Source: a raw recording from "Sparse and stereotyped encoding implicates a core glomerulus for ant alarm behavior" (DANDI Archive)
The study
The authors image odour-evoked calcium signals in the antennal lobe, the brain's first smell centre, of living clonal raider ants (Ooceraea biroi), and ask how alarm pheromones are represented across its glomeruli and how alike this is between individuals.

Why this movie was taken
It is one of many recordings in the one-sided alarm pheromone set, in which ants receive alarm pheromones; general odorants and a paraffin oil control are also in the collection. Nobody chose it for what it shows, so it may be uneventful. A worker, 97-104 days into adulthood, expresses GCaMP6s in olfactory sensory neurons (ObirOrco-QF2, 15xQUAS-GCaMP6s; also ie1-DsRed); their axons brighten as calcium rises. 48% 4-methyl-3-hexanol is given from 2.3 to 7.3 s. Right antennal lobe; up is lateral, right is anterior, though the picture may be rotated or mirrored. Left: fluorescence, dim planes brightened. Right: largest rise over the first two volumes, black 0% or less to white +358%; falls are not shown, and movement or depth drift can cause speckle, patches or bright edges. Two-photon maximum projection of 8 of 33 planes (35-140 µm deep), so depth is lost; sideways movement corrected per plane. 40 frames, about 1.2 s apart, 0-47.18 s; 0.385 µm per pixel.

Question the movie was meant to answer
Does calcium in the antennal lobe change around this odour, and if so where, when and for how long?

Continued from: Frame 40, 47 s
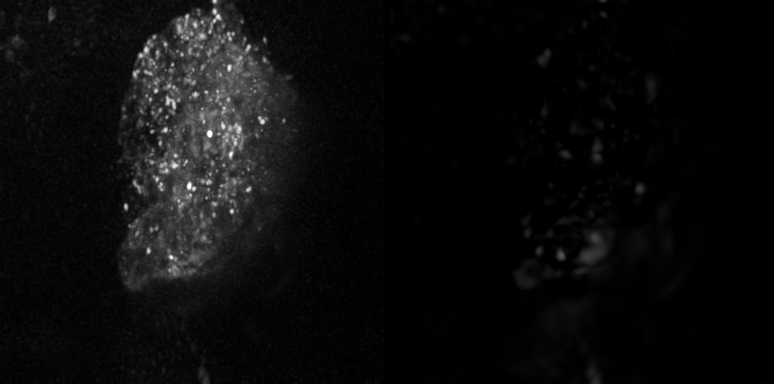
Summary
Olfactory sensory neurons carry odour signals from the antenna to glomeruli in the antennal lobe. GCaMP6s reports calcium in their axons, so the movie shows sensory input, not the output of the unlabelled partner neurons. At 0 s the lobe is at rest. After 4-methyl-3-hexanol (2.3-7.3 s), compact rises appear in a lateral glomerulus, which leads at 6 s, and in two anterior ones by 7 s. Calcium in the ring-shaped anterior glomerulus climbs fastest, saturating the scale near 10 s, and is falling by 11 s. The second anterior glomerulus fluctuates around a plateau until about 21 s. The lateral one fades from about 13 s to a small remnant by 29 s, although movement blurs its decay. The ring has about a sixth of its peak left at 33 s and is almost back by 47 s. Two weaker medial places, one compact and one shell-shaped, rise by 7-10 s and fade by about 33 s; they are probably further inputs. Other medial signals, at 4-6 s and after 30 s, come and go with tissue moving in depth. Most of the lobe shows no convincing rise, in line with the sparse alarm pheromone responses reported for this species (PMC11265976).

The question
Mostly answered. Calcium rises after odour onset in three separate glomerulus-sized areas, one near the lateral end and two along the nominally anterior side, and probably in two weaker medial ones. The rise is absent at 0 s, emerges at 6-7 s, is strong at 10 s, persists at 18 s, is weak at 33 s and is nearly gone at 47 s. The delay of nearly 4 s may be largely delivery, since the laboratory's published protocol has a 3 s lag (PMC11265976). A second recording of this ant with the same odour shows rises at the same five places from about 6-9 s, again lateral first. With 3% 6-methyl-5-hepten-2-one this ant shows no glomerular rise in those seconds, but does show the arcs and spot that movement produces medially. That differs in dose as well as odour, and no paraffin oil trial was compared, so specificity is not settled. The ring's exact peak is hidden by saturation, only 8 of 33 planes are shown, and decreases are invisible in the rise map.

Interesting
First, the strongest glomerulus has a dim core at 10 and 18 s, in fluorescence as well as in the rise map, and a medial responder has the same form. Sensory terminals may line the shell, leaving the core to other neurons; in honeybees, sensory axons branch mainly in the outer region of glomeruli (PMC4148592). I am moderately confident, since merged planes could distort the shape. Single planes, or staining for synapses and projection neurons, would test this.

Second, the ring declines from about 11 s, whereas the second anterior glomerulus holds until about 21 s; once falling, it is no slower. Receptors may adapt differently, or local inhibition may act unequally on their terminals. My confidence is low to moderate, because the plateau swings by up to a third between volumes with tissue position, and in this ant's second recording the second anterior glomerulus did not outlast the ring. Repeated pulses with motion-corrected full stacks come first; GABA receptor blockers and antennal recordings could then test the cause.

Third, the ring takes about 12 s to halve after its peak, although the odour lasted only 5 s. Residual odour or continued firing probably adds to slow clearance and the indicator's kinetics: in flies, intense odour keeps sensory neurons firing after the pulse (PMC4994068). Antennal recordings with an odour sensor beside the antenna would separate these.

